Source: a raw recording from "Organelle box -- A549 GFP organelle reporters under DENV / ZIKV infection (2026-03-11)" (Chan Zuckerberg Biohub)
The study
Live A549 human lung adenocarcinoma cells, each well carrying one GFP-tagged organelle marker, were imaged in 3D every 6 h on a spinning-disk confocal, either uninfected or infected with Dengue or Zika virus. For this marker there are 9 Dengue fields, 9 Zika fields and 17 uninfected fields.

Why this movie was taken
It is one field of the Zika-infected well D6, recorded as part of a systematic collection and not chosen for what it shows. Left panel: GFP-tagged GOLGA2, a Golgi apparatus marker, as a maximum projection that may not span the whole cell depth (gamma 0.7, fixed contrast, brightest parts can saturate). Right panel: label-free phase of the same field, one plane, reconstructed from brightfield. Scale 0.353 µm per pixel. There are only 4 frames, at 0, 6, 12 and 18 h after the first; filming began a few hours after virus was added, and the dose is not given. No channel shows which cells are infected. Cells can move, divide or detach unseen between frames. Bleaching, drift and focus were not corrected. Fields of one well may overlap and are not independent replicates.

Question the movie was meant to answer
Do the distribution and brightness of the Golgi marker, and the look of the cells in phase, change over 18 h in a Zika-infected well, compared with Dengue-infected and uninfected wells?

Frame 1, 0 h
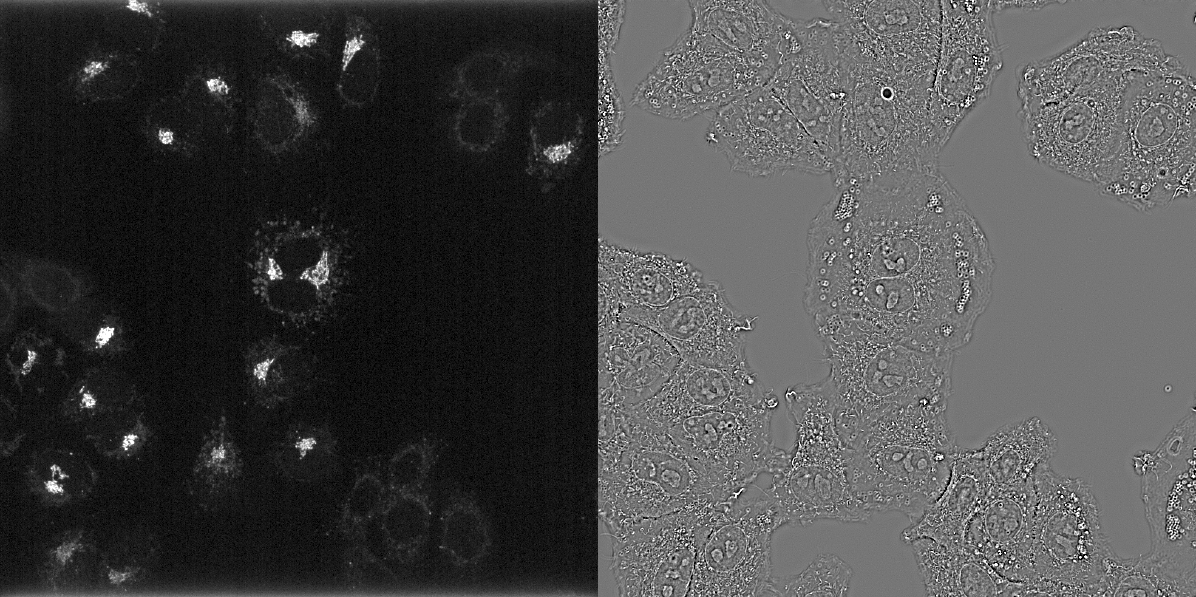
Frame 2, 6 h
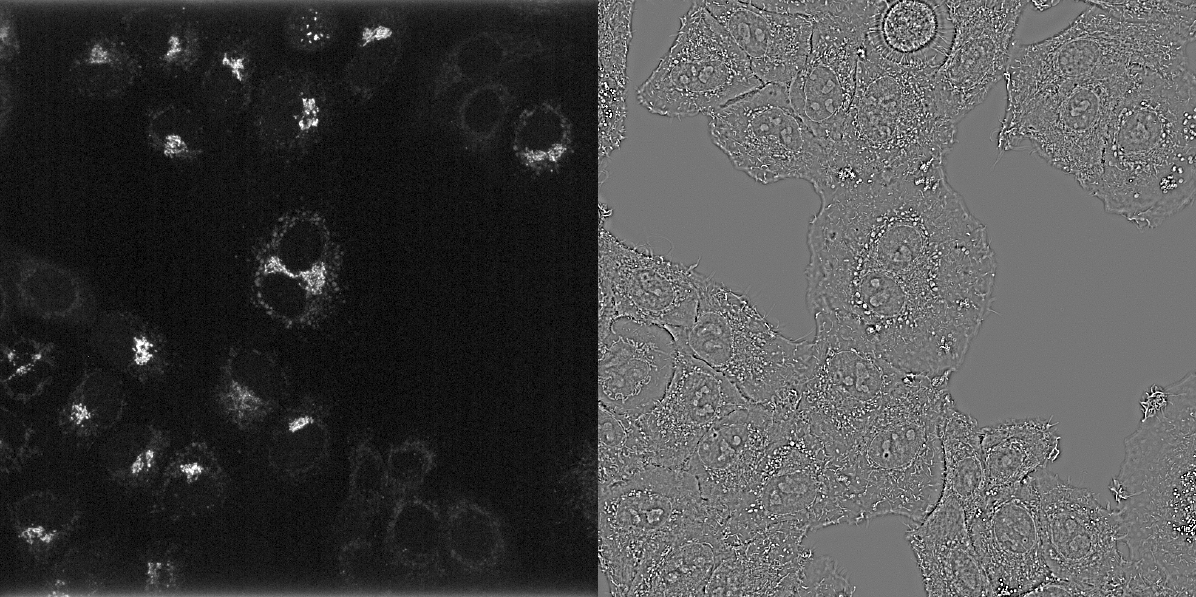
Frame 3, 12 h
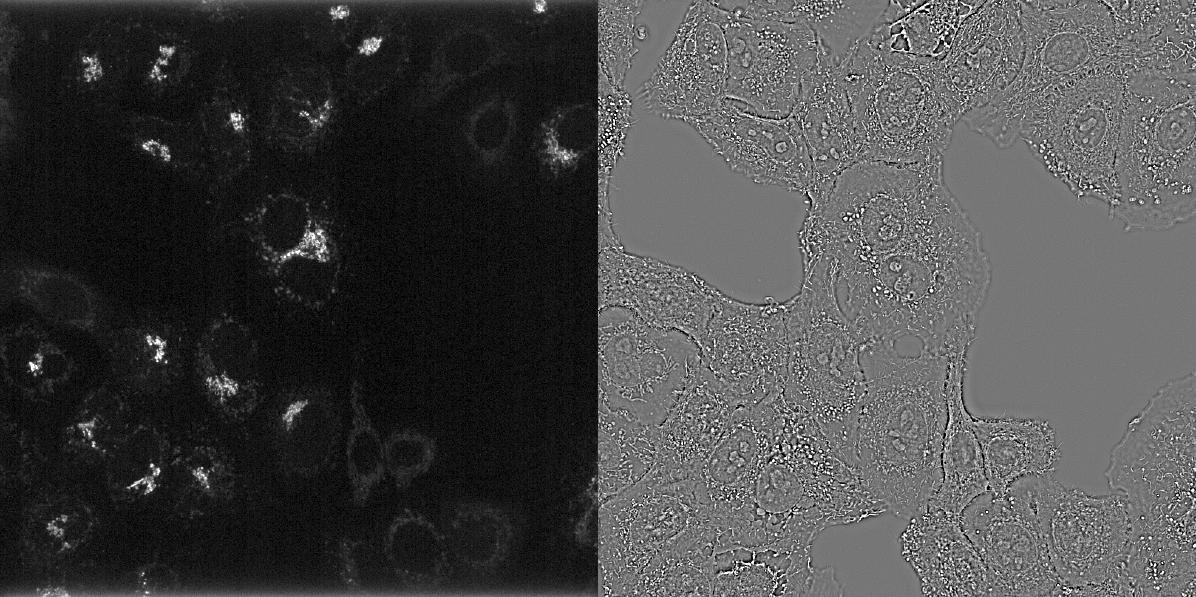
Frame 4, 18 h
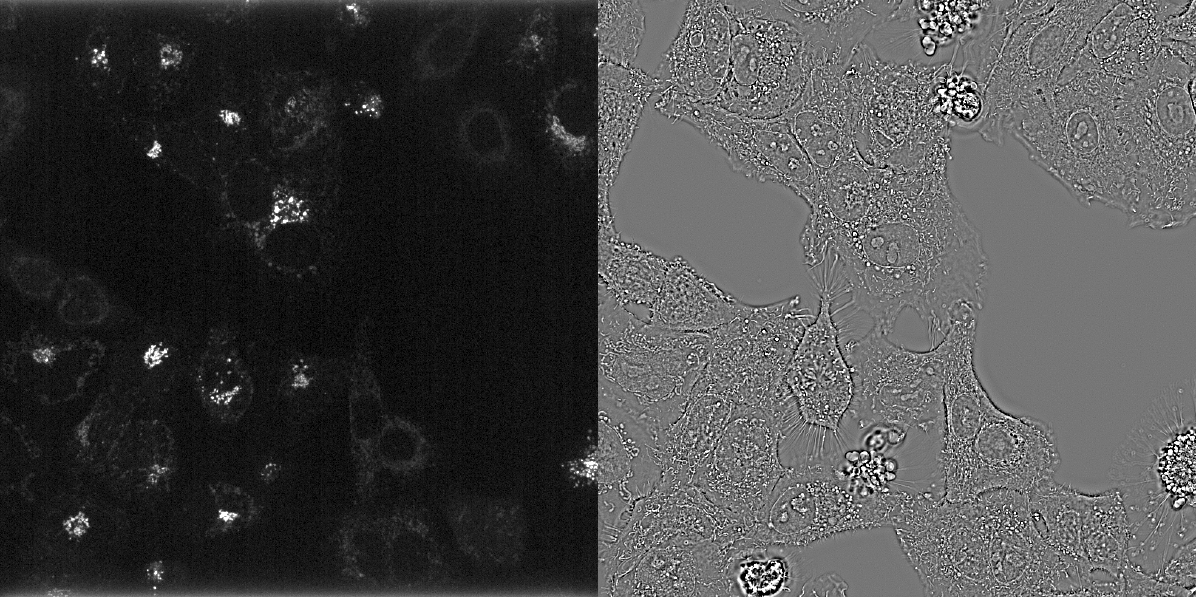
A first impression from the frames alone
Ribbons drawn into strands at 12 h are followed by faint, dispersed marker at 18 h in cells that stay attached and flat. Seen: three ribbons are drawn into strands or beads at 12 h, and at 18 h the same positions hold only faint, widely spread signal, with at most a small remnant cluster, while nearby Golgi stay bright. The cells are still spread, so this is not the rounding and blebbing route. Established: GM130 leaves Golgi membranes when its tethering is lost, and diffuse GM130 has been reported in Zika- and Dengue-infected Vero and BHK-21 cells (PMC8648732). Inference: stretching may be an intermediate before GOLGA2 is released or cleaved, a form of Golgi loss that precedes or is independent of death. The same order in three cells makes it a candidate sequence, although cell identity across 6 h is assumed.

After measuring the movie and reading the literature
Three Golgi fade in a Zika-infected well
In one Zika-well field, 3 of 10 followed bright Golgi lost much of their brightest signal between 12 and 18 hours while the cells stayed attached, but such fades were not significantly more frequent in the Zika fields than in Dengue and uninfected fields, and nothing shows which cells were infected.

The test that matters most came out against a Zika-specific sequence. Among linked Golgi, partial fades were 5 of 93 intervals in three Zika fields and 2 of 106 in one Dengue and two uninfected fields (p = 0.26), and 2 of 59 without this movie (p = 0.62). There is no infection marker, z-stack or second Golgi marker, so cause cannot be tested.

What is seen is narrower. The Golgi normally sits beside the nucleus as a compact ribbon marked by GOLGA2 (GM130). In this field 3 of 10 linked bright Golgi faded from 12 to 18 h, and 0 of 24 in the earlier intervals; 5 more could not be linked. Two neighbouring island cells lost about half their unthresholded signal and the upper cell a fifth, while two measured neighbours rose. Field-wide bleaching or focus cannot be the whole cause. However, one of those neighbours had dimmed to a peak of 0.35 and then recovered, so part of such dimming can reverse.

Wide dispersal is shown in only 1 of 3 cells; in the island pair the remaining signal narrowed and one keeps a cluster. The upper cell was diffuse at 0 h and compact at 6 h. Drawn-out Golgi at 12 h are typical of this field and the Dengue field, less common but present in uninfected ones, so strands do not predict fading. The cells remain attached, but in two a granular mesh hides the nucleoli.

One cell in ZIKV_7 looks the same by eye: compact, strands, then fainter. Dim, loose Golgi are more frequent in the Zika fields at 18 h (16 of 73 versus 7 of 86), but the pooled share was already 11 of 61 at the first frame and did not rise. Field GFP fell to 0.70-0.83 in Zika and stayed at 0.92-1.12 elsewhere, uncorrected for cell number. All Zika fields come from one well.

My best reading, an inference at about 45%, is Golgi reorganisation linked to infection. The projection could have produced the fade if thickening cells lift their Golgi out of range; the slight loss of fine detail fits. Normal fluctuation and coming death also remain open.

The dataset has no paper. The nearest paper opened, PMC8699624, reports GM130 more dispersed around the Zika viroplasm at 24 h in fixed cells; PMC8648732 reports fuzzy GM130 at 48 h and PMC8435300 withered Golgi by electron microscopy. Only a live order with dimming would be new, and three cells plus one do not establish it.

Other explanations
1. Geometry or projection (about 25%). The maximum projection may not span the cell, so a thickening cell could carry its Golgi out of range, and it could produce the result. For: the nucleus is hidden in the single phase plane, and fine GFP detail falls (0.33 to 0.25, 0.35 to 0.29, 0.30 to 0.23; ZIKV_7 cell 0.26 to 0.21). Against: strands still resolvable, neighbours sharp. Not excluded.
2. Normal fluctuation or mistaken identity (about 15%). For: the fade rate does not differ from controls; a neighbour dimmed and recovered; the upper cell goes diffuse, compact, diffuse; uninfected fields also contain dim-dispersed Golgi (0-3 per frame). Against: A and B keep their paired position beside the same neighbours.
3. Pre-death stress (about 13%). Blebbed debris lies near at 18 h; the film ends, so fate is unknown. May coexist with infection.
4. Mitosis (about 2%): three flat cells together without rounding is unlikely.
Rejected as sole cause: field-wide bleaching, drift or focus.

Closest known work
PMC8699624 (opened at passages) is nearest. In Zika-infected SNB19 cells fixed at 24 h, GM130 goes from one contiguous unit to a more dispersed structure at the viroplasm surface and core. Same: cis-Golgi dispersal, similar time. Different: fixed, other line, viral marker; no per-cell order and no loss of marker in the passages read. What is left as new is only a possible live order with dimming, in 3 cells here and 1 in ZIKV_7.
PMC8648732 (opened): fuzzy cytoplasm-wide GM130 in Dengue- and Zika-infected Vero, BHK-21 and C6/36 at 48 h, read as Golgi stress. GOLGA2 mRNA rose at 24 h in BHK-21, the opposite direction to dimming, though a tagged reporter need not follow it.
PMC8435300 (opened at passages): canonical Golgi absent or withered in Zika-infected glioblastoma by electron tomography; cites altered GM130 in Huh7 (Cortese 2017, not opened) and a contrary well-defined Golgi in Vero (Rossignol 2017, not opened).
PMC10754076 (opened at passages): live perinuclear convergence of Zika ER compartments; the passages returned no Golgi time course.
PMC6972958 (opened at passages): Golgi stress degrades GM130 and disperses the Golgi; a possible mechanism, untested here.

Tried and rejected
- First dispersed score: its phase filter removed living coarse-textured cells and it caught 1 of 3 target cells. Replaced in a check without the filter; the new one recovers 3 of 3, and shows a standing Zika-other difference, not a rise.
- Nearest-neighbour linking: recovers the three cells, but misses the ZIKV_7 cell. Hits falling to near zero were mostly displaced Golgi. Of the partial fades outside this movie, inspection suggests ZIKV_7 (400,240) and uninfected (228,308) are displaced or neighbouring Golgi and Dengue (524,43) sits at debris; these judgements were not blinded and the reported counts keep them all.
- Whole-field phase registration gave unreliable drift and was not used.
- Texture SD over the nucleus: not specific.
- Strands as a special intermediate: not supported, since they are common in non-fading Golgi of the same and the Dengue field.

